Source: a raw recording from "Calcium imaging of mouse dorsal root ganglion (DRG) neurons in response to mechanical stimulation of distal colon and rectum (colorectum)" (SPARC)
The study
The authors remove the mouse colorectum with its nerves and DRGs still attached, keep them in warm Krebs solution, stimulate the colorectum mechanically and then chemically, and image one whole ganglion at a time to find which neurons respond and where they lie.

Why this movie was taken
It is one of many recordings made across ganglia (T12 to S1), mice and stimuli, and was not chosen for what it shows. It shows the L5 DRG of a female, 16.7 weeks, saline group. VGLUT2 sensory neurons express GCaMP6f (brighter when calcium rises). The stimulus, inferred from the file name, is probably graded colorectal distension (15 to 60 mmHg); onset times are not recorded. Top: widefield fluorescence, reduced in size. Bottom: the same field, aligned, showing each spot's rise over baseline relative to its surroundings (black none, white 4%), lightly smoothed. It hides field-wide changes; focus shifts, movement or debris can also light it up, and rings or crescents during shifts are probably dust. 175 frames cover 0 to 34.8 s, one kept in 12, so brief events may be missed. Scale not recorded; the record's frame rate and pixel size do not fit this file. Only a small share of the neurons serve the colon.

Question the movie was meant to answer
Do any neurons in this ganglion change calcium during the recording, and if so which, where and when?

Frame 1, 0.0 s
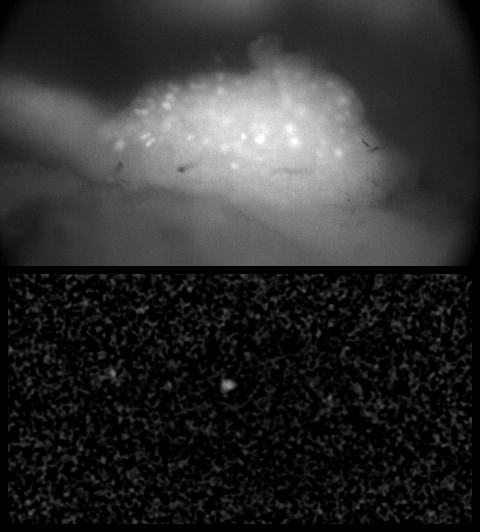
This L5 ganglion houses the cell bodies of sensory neurons whose single axon splits, one branch running to the periphery and the other to the spinal cord. The pale band entering at one end is probably the attached nerve or root. When the colorectal wall is stretched, mechanically gated channels in afferent endings depolarise them. Spikes travel toward the cord and can also invade the cell body, where voltage-gated calcium channels open and GCaMP6f brightens. Most L5 neurons serve the hindlimb and skin, and in mice colonic afferents lie mainly in thoracolumbar and lumbosacral ganglia to either side, so few responders are expected.

Most neurons now appear to be at rest. Dozens of somata stand out against a haze of out-of-focus tissue, but their steady brightness reflects indicator level and depth as well as calcium, so the brightest need not be active. In the change map, one soma-sized spot in the central ganglion already sits above baseline, and it does not match the most brightly labelled somata. It is probably a dimmer neuron firing spontaneously or recovering from earlier activity. A weaker spot near the nerve-entry end is less certain. With stimulus onset unknown, neither can yet be tied to distension.

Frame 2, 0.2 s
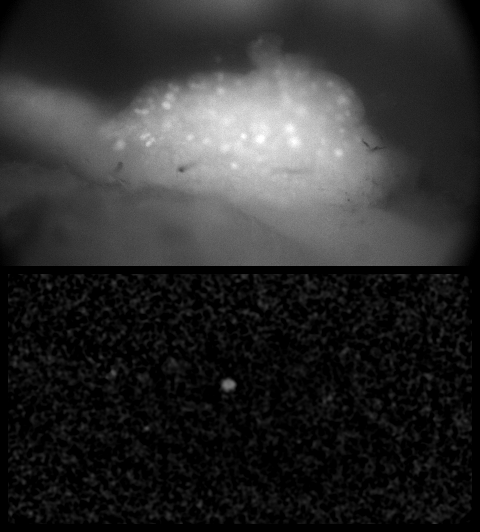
The central neuron still holds raised calcium, and no other cell has clearly joined it. Its signal persists in the same place as a compact, rounded, soma-sized spot while the surrounding flicker changes, which strengthens the case for a real cell body over noise. The spot lies over one of the softer, dimmer somata in the fluorescence view, so this neuron is probably somewhat deeper or holds less indicator.

Its brightness has hardly changed in 0.2 s, but that says little about ongoing firing. After spikes stop, pumps and buffers take time to clear calcium from a large soma, and GCaMP6f adds its own delay, so a slow decline and continued low-rate firing would look alike here.

The weaker spot near the nerve-entry end has faded almost into the background, so it is not yet evidence of a second active neuron. Nothing suggests a group response such as distension might recruit.

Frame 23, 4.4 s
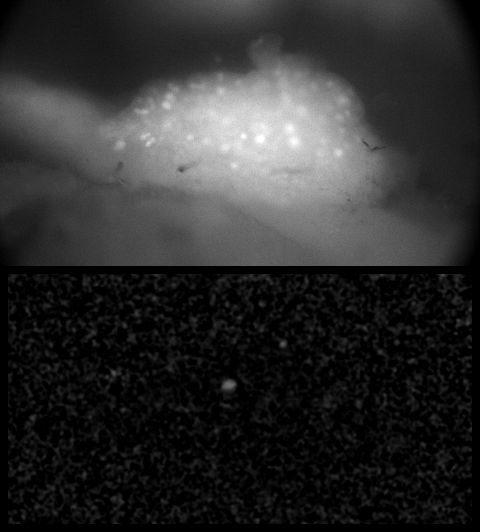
The central neuron has kept its calcium raised for more than 4 s, with small fluctuations but no steady fall. This makes simple recovery from one short burst less likely, because in DRG somata GCaMP6f usually returns to baseline within 1 to 2 s (PMC6513768). Continued low-rate firing, each spike topping up calcium before pumps clear it, is a better guess. Slow release from mitochondria after a heavier load could also hold a plateau, and these frames cannot separate the two.

A second neuron has probably begun taking in calcium near the ganglion's outer margin, at the base of the small tissue protrusion. Its spot is absent at 3.4 s, emerges at about 3.7 s and climbs steadily through 4.4 s while the tissue stays still. It is smaller and fainter than the central cell, but a rise over four successive steps in one place fits calcium building over several spikes better than noise.

The faint spot toward the nerve-entry end has not strengthened, and the other neurons show no recruitment.

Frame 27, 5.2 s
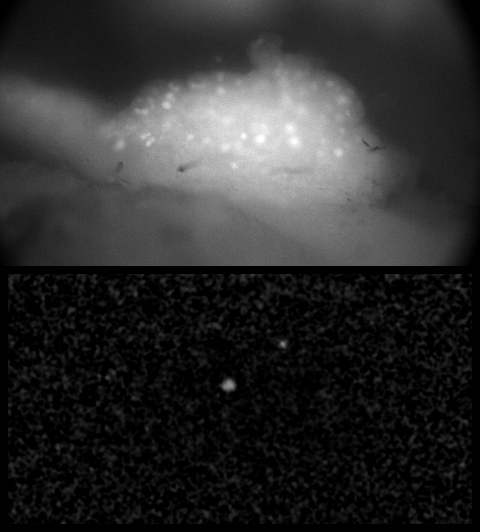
A second neuron has now joined the central one. The spot near the outer margin, at the base of the small protrusion, has held its place since about 3.7 s and is brighter now than at 4.4 s. Noise would be expected to move or vanish between frames, so this looks like a modest calcium rise built up by a few spikes or continued low-rate firing. Its small footprint could mean a small soma, or a larger one of which only the brightest part clears the noise.

The central neuron remains elevated and brightens slightly, which again argues against simple recovery and fits continuing calcium entry.

The ganglion shifts very slightly near 5.0 s. It does the same at the same moment in another distension recording of this ganglion, but not in a repeating pattern during mucosal shear, so this is probably the first, weakest distension step tugging through the attached nerve. The second neuron's rise began about 1.2 s earlier, so that step did not start it; separate inputs or spontaneous firing are likelier.

Toward the nerve-entry end, only faint flicker comes and goes.

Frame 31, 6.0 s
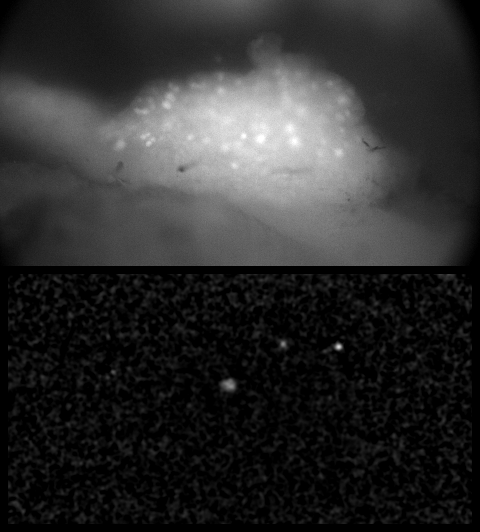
A third site has become active, probably another neuron taking in calcium. It lies at the outer margin, beyond the second cell and away from the nerve entry. Its signal is barely detectable at 5.4 s, then climbs at each step to become the brightest in the map by 6.0 s. GCaMP6f typically peaks within a few tenths of a second or less after a lone spike, so this continued climb is better explained by a train of spikes, each opening somatic calcium channels before pumps clear the last load.

A faint tail extends from the spot toward the ganglion's interior. It could be the cell's stem axon or a neighbouring soma. The tissue holds still from 5.2 s, so a moving edge does not explain the growth of the spot.

The second neuron holds its modest rise, and the central one stays elevated, perhaps slightly dimmer. The third cell starts about 0.4 s after the slight shift that probably marks the first distension step, whereas the second began more than a second before it. A response of the third cell to that step is possible, but chance spontaneous firing would look the same.

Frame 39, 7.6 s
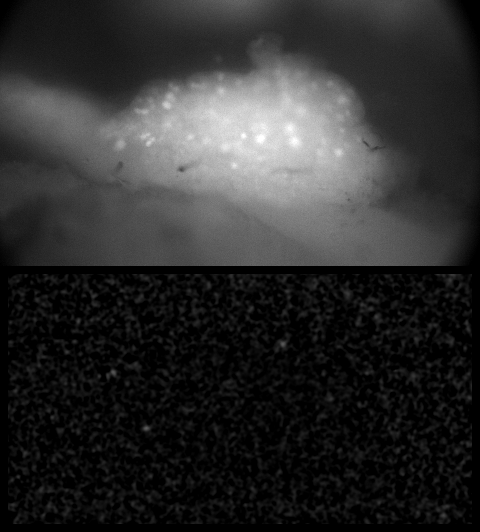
Two of the three active neurons have returned toward rest, probably because their firing stopped or slowed and pumps and exchangers cleared the calcium. The outer-margin neuron peaks at 6.2 to 6.4 s, dims sharply by 6.8 s and is nearly lost by 7.0 s. A rise and fall this compact fits a brief spike train followed by GCaMP6f decay. Its tail has gone too, so it remains unexplained.

The central neuron fades over the same period, more gradually, until it is almost indistinguishable from background. After its long plateau, this favours low-rate firing that ended over slow mitochondrial release, without proving it. The ganglion stays still and in unchanged focus while both cells dim, so these are calcium falls. The second neuron stays weakly raised.

Both declines happen while the tissue still holds the displaced position that probably marks the first distension step. The outer-margin cell could be a rapidly adapting response to it, but the central cell was active long before, so a shared distension drive looks unlikely. Faint spots toward the nerve-entry end, one new at 7.6 s, still need to persist.

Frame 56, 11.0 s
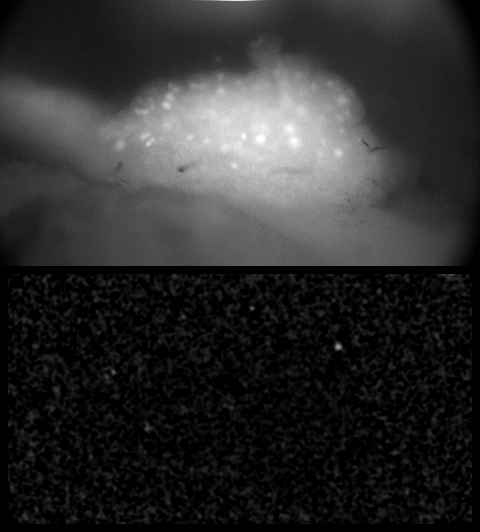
The outer-margin neuron, beyond the second cell, is firing again in separate brief bursts. Its calcium peaks at 9.0 s, sinks, peaks again at 10.0 s, sinks almost to rest by 10.6 s, and is high once more at 11.0 s. Each transient rises within about 0.4 s and fades within about half a second, which fits one spike or a short burst followed by clearance, about once a second. The site is the same as that of the neuron that peaked near 6.2 s, so this is one cell firing repeatedly. It fires in the same place in distension and shear recordings of this ganglion, which favours spontaneous activity.

The second neuron fades and is lost by 9.2 s, probably as its firing stopped and calcium was cleared.

Another neuron has probably been active at the ganglion's lower edge toward the nerve entry. Its compact spot appears by 7.6 s, peaks near 8.2 s and lingers weakly to 11.0 s, and a soma-sized spot lights up there in a shear recording too. The doublet at the nerve entry and a faint point at the protrusion's edge also persist, but slight tissue movement could produce both.

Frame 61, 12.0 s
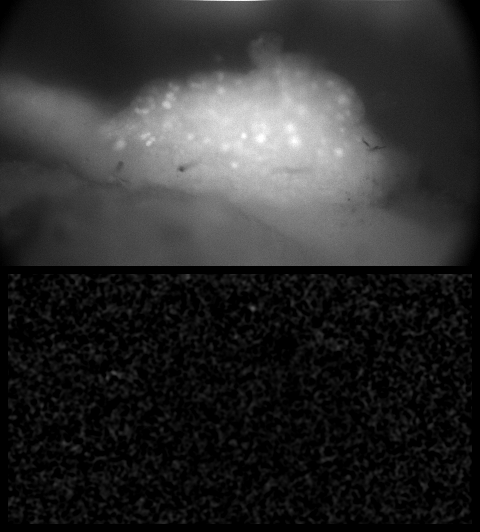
The outer-margin neuron has probably stopped firing and is clearing the calcium from the last of its bursts. Its signal peaks at 11.2 s, falls by nearly half by 11.4 s, and is close to background by 12.0 s. This decline of about 0.8 s matches the end of its first spell near 7 s and the 1 to 2 s in which GCaMP6f usually recovers in DRG somata (PMC6513768), as expected when spikes cease and pumps, exchangers and buffers lower calcium.

The ganglion shifts again at about 11.2 s, slightly further than near 5 s and at the same time as in another distension recording of this ganglion. This probably marks the second distension step. No neuron clearly starts to fire with it, and the one active cell falls silent just afterwards, so nothing here points to recruitment by that pressure.

The doublet at the nerve entry changes from a point to a pair and then a short streak as the tissue moves. A soma should keep its outline, so movement is the likelier cause. The neuron at the lower edge toward the nerve fades to background, and the point at the protrusion's edge persists, still ambiguous.

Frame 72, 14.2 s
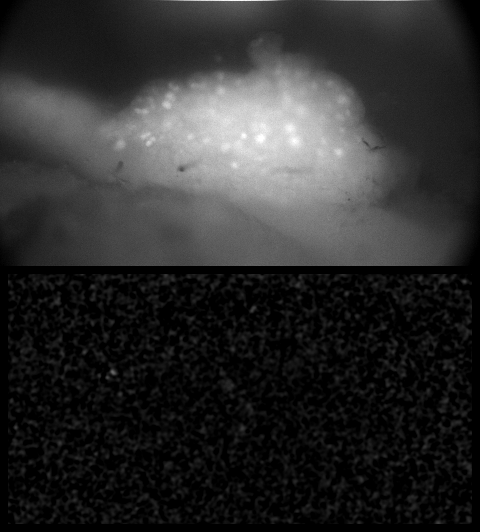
Most of the ganglion's neurons remain quiet, but the central neuron may be starting to take in calcium again. A faint, broad patch is present from 13.6 s and still visible at 14.2 s, in the same place as the soma that was active in the opening seconds. It is softer and weaker than before, as a smaller calcium load in a deeper soma would look once its light scatters through overlying tissue. It barely exceeds the flicker, so it must strengthen to be convincing. The rise begins more than 2 s after the shift that probably marks the second distension step, and the tissue is still, so movement does not explain it.

A speck on its side away from the protrusion is also just beginning to emerge.

The outer-margin neuron stays at baseline for the 2 s after its last burst, so its firing has probably stayed low or stopped.

The small doublet at the nerve entry waxes and wanes without a clear rise and decay, and it sits on the ganglion's edge, which again favours slight movement over spiking. The point on the protrusion stays raised to about 13 s, then weakens, and is equally unconvincing.

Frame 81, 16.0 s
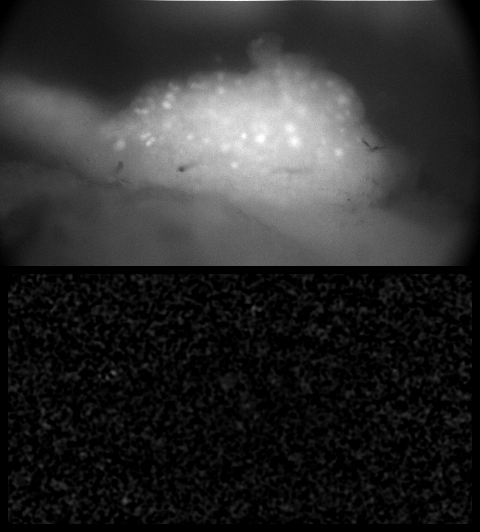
At least two neurons in the central ganglion are now probably taking in calcium. The patch in place at 14.2 s sharpens into a rounded, soma-sized spot by 15.4 s, holds through 15.6 s and is almost lost by 16.0 s. It sits where the first active soma lay, so this is probably that central neuron firing again, more weakly. A smaller spot nearby, on the side away from the protrusion, grows steadily from 14.2 s, peaks near 15.4 s and is still visible at 15.8 s.

A third spot, between this pair and the nerve-entry end, is clear from 15.0 to 15.4 s and gone by 15.8 s. It could be a neuron firing one or a few spikes.

All three rise late in the period when the ganglion is held in the displaced position that probably marks the second distension step, 2 to 4 s after it began. That allows a slow shared drive, but staggered onsets fit chance firing as well. The tissue was still while they brightened, so the rises are calcium; it slips back near 16.0 s, which could hasten their loss. The doublet at the nerve-entry edge still only flickers.

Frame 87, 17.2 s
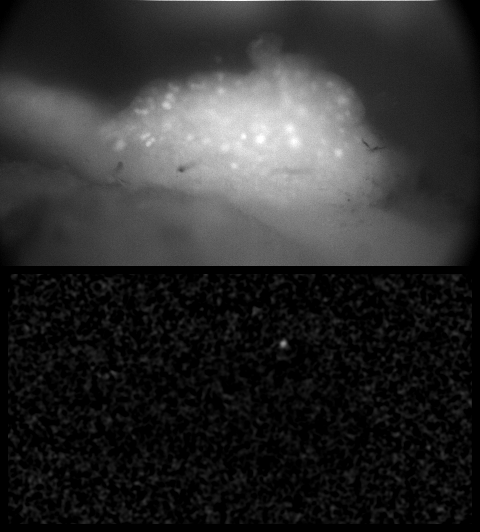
A neuron near the outer margin, at the base of the protrusion, has just begun taking in calcium. Its soma is at background until 16.2 s, detectable by 16.6 s, clear by 17.0 s and brightest at 17.2 s. A rise continuing over about 0.6 s in a compact, fixed spot fits a short spike train loading the soma faster than pumps clear it, though one or two spikes with slow spread of calcium through a large soma cannot be ruled out.

The site matches the second neuron, active from about 3.7 to 9 s, so this is that cell firing again. Its rise is steeper than before, suggesting more closely spaced spikes.

The central pair falls quiet, and no other neuron clearly rises with this one. The ganglion has just relaxed to its resting position, so the cell starts between probable distension steps. A single cell reactivating alone, with no step to drive it, looks like independent firing. The nerve-entry doublet still only flickers.

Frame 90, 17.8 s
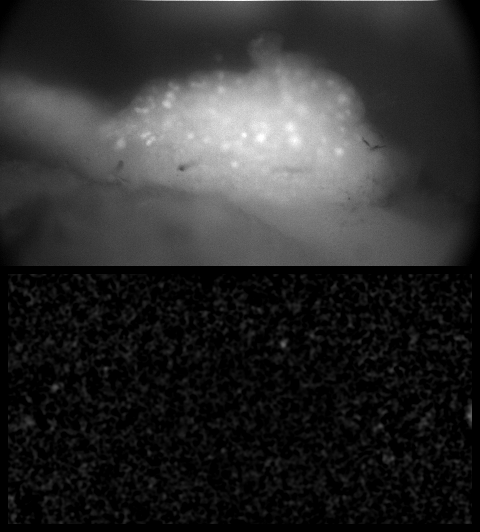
The neuron at the base of the protrusion keeps its calcium raised. It stays bright through 17.6 s and looks dimmer at 17.8 s, exactly when the whole ganglion jumps, so movement may account for the dip and there is no clear sign that the cell has stopped firing. Spikes probably still replace what its pumps remove.

The jump at about 17.7 s is larger than the earlier shifts near 5.0 and 11.2 s. The same sequence, with the same timing, occurs in another distension recording of this ganglion and is absent during mucosal shear. The laboratory's published protocol uses 5-s steps of 15, 30, 45 and 60 mmHg (PMC6513768), so this is probably the third step, the inflating colorectum tugging the ganglion through its nerve. The neuron began its rise about 1.2 s before it, and so was not started by it.

No other neuron convincingly joins at the jump. Faint patches appear along the nerve and beyond the ganglion's far end as the tissue moves, so movement explains them better than spiking. The nerve-entry doublet smears into a streak, again favouring movement.

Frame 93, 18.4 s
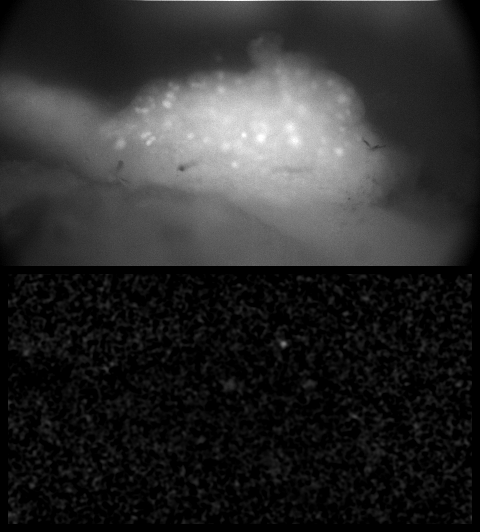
The neuron at the base of the protrusion is still active; calcium is probably still entering its soma. After the ganglion's jump its signal is back by 18.0 s to nearly its earlier level and stays compact and clear through 18.4 s. Further spikes probably top up calcium as pumps remove it, as in its earlier plateau. The patches along the nerve and beyond the far end fade over the same interval, as the tissue settles in its new position.

The central neuron also appears to be taking in calcium again: a broad, faint patch emerges at its site by 18.2 s and is clearer at 18.4 s, its light probably blurred by overlying tissue. It rises about half a second after the shift that probably marks the third distension step. A response to that pressure is possible, but this cell has also fired between steps, and fires in a shear recording with no such shift.

A second patch, further from the nerve entry, is fainter still. Appearing just as the tissue settles, it could equally reflect a small focus change, and must sharpen or persist to count.

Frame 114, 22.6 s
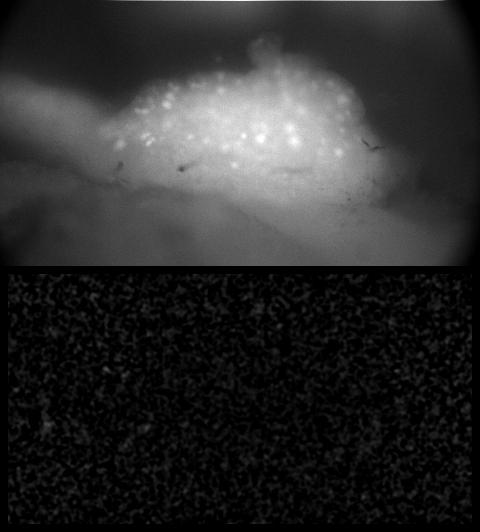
The active neurons have fallen quiet, and most of the ganglion is now at rest. The neuron at the base of the protrusion keeps its calcium raised through 19.2 s, fades by 19.8 s, flickers up weakly near 20.7 s and reaches background by about 21.5 s, as expected once spiking thins out and pumps and buffers clear the load. Its spell lasted about 3 s before this slow tail, and it ended while the tissue was still held displaced.

The central neuron strengthens and becomes more compact, peaks near 19.0 s, and is nearly lost by 20 s, so it probably fired briefly. The other patch never sharpens and remains doubtful. Both cells quieten well before the third probable distension step ends, which argues against sustained responses to that pressure.

The ganglion slips back to its resting position between 22.4 and 22.8 s, about 5 s after the jump, in keeping with a timed pressure step. The central site flickers up weakly from 22.2 s, just before this. Faint new patches beside the nerve at 22.6 s suggest movement, since some lie outside the ganglion. The spot at the nerve-entry edge still flickers without a clear rise and decay.

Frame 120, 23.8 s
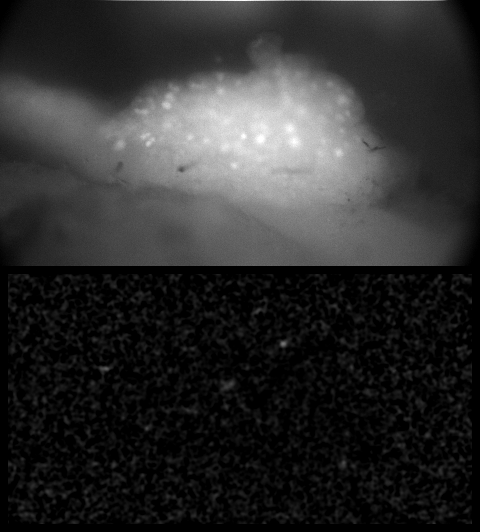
The neuron at the base of the protrusion has begun a third active spell. Its soma is barely above background at 22.8 s, faint at 23.0 s, clear by 23.2 s, and stays compact and bright through 23.8 s. This site had been quiet for only about a second, and its return in the same place strengthens the case for one neuron that fires intermittently. As in its second spell, calcium builds within about half a second and then holds, which fits continued spiking balancing removal by pumps.

The central neuron takes in calcium at the same time: a broader, fainter patch at its site persists from 23.0 s. The ganglion has relaxed to its resting position, so both cells are firing between probable distension steps.

A new faint spot appears at the ganglion's lower margin, away from the protrusion, at 23.6 s. It keeps its place at 23.8 s with the tissue still, so another neuron may be starting to take in calcium.

The patch beside the nerve peaks near 22.8 s, as the tissue slips back, and fades as these rise. The nerve-entry spot disappears, then returns as a streak, still unlike a soma.

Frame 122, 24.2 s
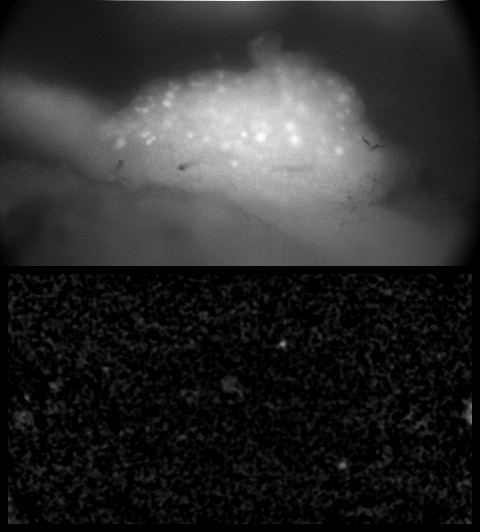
The neuron at the base of the protrusion keeps its calcium raised, probably because continued spikes replace what its pumps remove. Its compact signal holds from 23.8 to 24.2 s, even though the whole ganglion jumps at about 24.1 s. That steadiness supports a real calcium rise in one soma, now lasting about a second.

This jump is the largest so far and again matches the timing in another distension recording of this ganglion, so it probably marks the fourth and strongest distension step. The protrusion neuron started about a second before it.

The neuron at the lower margin, away from the protrusion, also started before the jump. It is faint at 23.8 and 24.0 s and compact and clear by 24.2 s. A dark speck lies beside it, but the signal appeared while the tissue was still, so it is more likely a soma taking in calcium than a displaced speck.

The central patch persists but spreads and loses definition by 24.2 s, as the jump blurs its signal. Patches at both ends of the field appear with the jump and lie outside the ganglion, so they reflect movement. The nerve-entry streak shrinks to a faint point.

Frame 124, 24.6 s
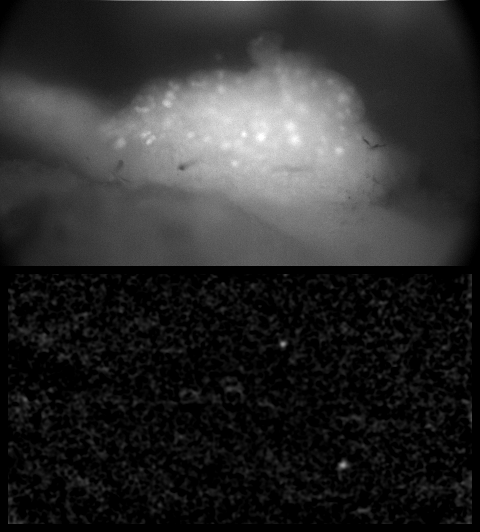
Two neurons hold raised calcium. The neuron at the base of the protrusion has stayed up for about 1.6 s since 23.0 s, with no decline through 24.6 s. Spikes arriving often enough to match pump clearance would explain this, as in its earlier spells.

The lower-margin neuron brightens from 24.2 to 24.6 s in one place, while the tissue holds its new position and the patches at both ends of the field fade. Calcium building up over several spikes would fit. A soma-sized spot also brightens exactly there during a shear recording with no such jump, so a neuron explains it better than the dark speck close by. Its onset came about half a second before the jump that probably marks the strongest distension step, so that pressure did not start it but could still be adding to it.

The central neuron's calcium is falling, which leaves a crescent beside its soma; a fainter ring lies further toward the nerve entry. A filled soma should not make such shapes, so these outlines are probably dust uncovered by the tissue shift. The ganglion shows no broad recruitment.

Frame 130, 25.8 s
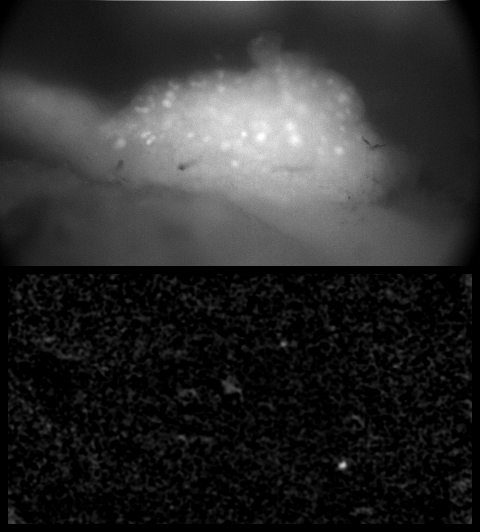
The lower-margin neuron continues to load calcium. Its spot stays fixed, reaches a first peak at 24.8 s, sags by 25.4 s and recovers by 25.8 s to a higher level than at 24.6 s. The tissue is still throughout, so this dip and rally fit spiking that slackens and resumes. The dark speck beside it keeps its distance and cannot explain the change.

The neuron at the base of the protrusion stays active. It holds through 25.4 s and is modestly dimmer at 25.6 and 25.8 s, nearly 3 s into this spell, probably because spikes come a little less often and pumps briefly gain.

The central neuron fires again: its signal reaches background by 25.4 s, then fills into a broad patch at its site at 25.6 s and holds at 25.8 s. It rises in one step with the tissue still, although faint dust arcs persist beside it. This comes about 1.5 s into the probable strongest distension step. Its delays after the second and third steps were about 2.4 and 0.5 s, too variable to show a response to pressure. No wider recruitment is evident.

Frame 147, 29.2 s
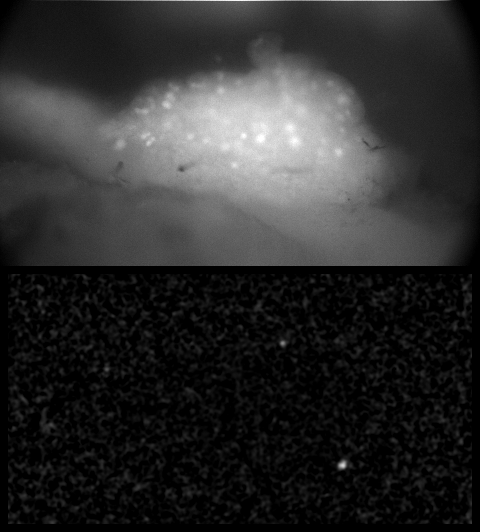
The lower-margin neuron reaches the strongest calcium rise of this interval. Its signal climbs to a peak near 27.3 s, about 3.7 s after its onset, eases by roughly a fifth by 27.8 s and then holds to 29.2 s. A climb this slow, in a still tissue, fits spikes arriving faster than the soma can clear calcium, followed by a steadier rate. It spans nearly all of the probable strongest distension step, but began before it.

The neuron at the base of the protrusion also keeps firing. Its soma recovers by 26.0 s and stays compactly raised to 29.2 s, so this spell now exceeds 6 s. GCaMP6f usually returns to baseline within 1 to 2 s in DRG somata (PMC6513768), so spikes must be replacing what pumps remove.

The central neuron peaks near 26.4 s and sinks to a faint trace by 28.0 s, probably because it stopped firing; the tissue has not moved. The dust arcs near it vanish only by 29.2 s, as the ganglion slips back from 29.0 s. No other neuron clearly joins, so there is still no sign of broad recruitment.

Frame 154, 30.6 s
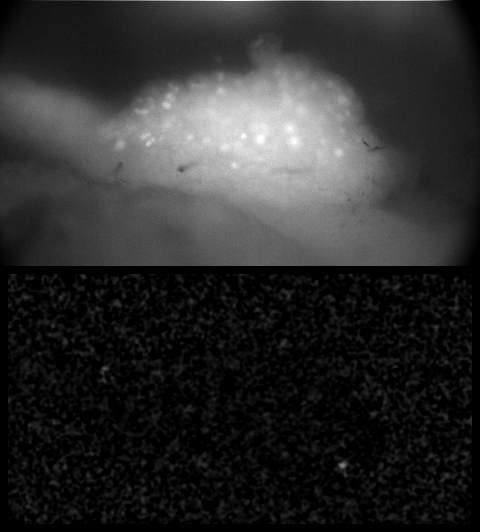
The neuron at the base of the protrusion has probably slowed its firing, leaving pumps, exchangers and buffers to clear much of its calcium. Its soma is compact at 29.2 s, dims by 29.6 s, and from 30.0 s is a faint patch at about half its earlier level. Losing this much signal in under a second fits GCaMP6f decay once spikes top it up less often, and supports the idea that low-rate firing had sustained this spell of about 7 s.

The lower-margin neuron is also clearing calcium. Its signal stays in place and falls steadily from 29.4 s to about half by 30.6 s. Most of this happens after the ganglion has settled back, so falling calcium explains it better than movement. The fall begins just after the probable strongest distension step ends at about 29.1 s, which is suggestive, but its rise preceded that step. The slow decline implies that firing tapers instead of stopping at once.

The nerve-entry spot only flickers, ending as a short streak. No other neuron rises, so the ganglion is moving toward rest.

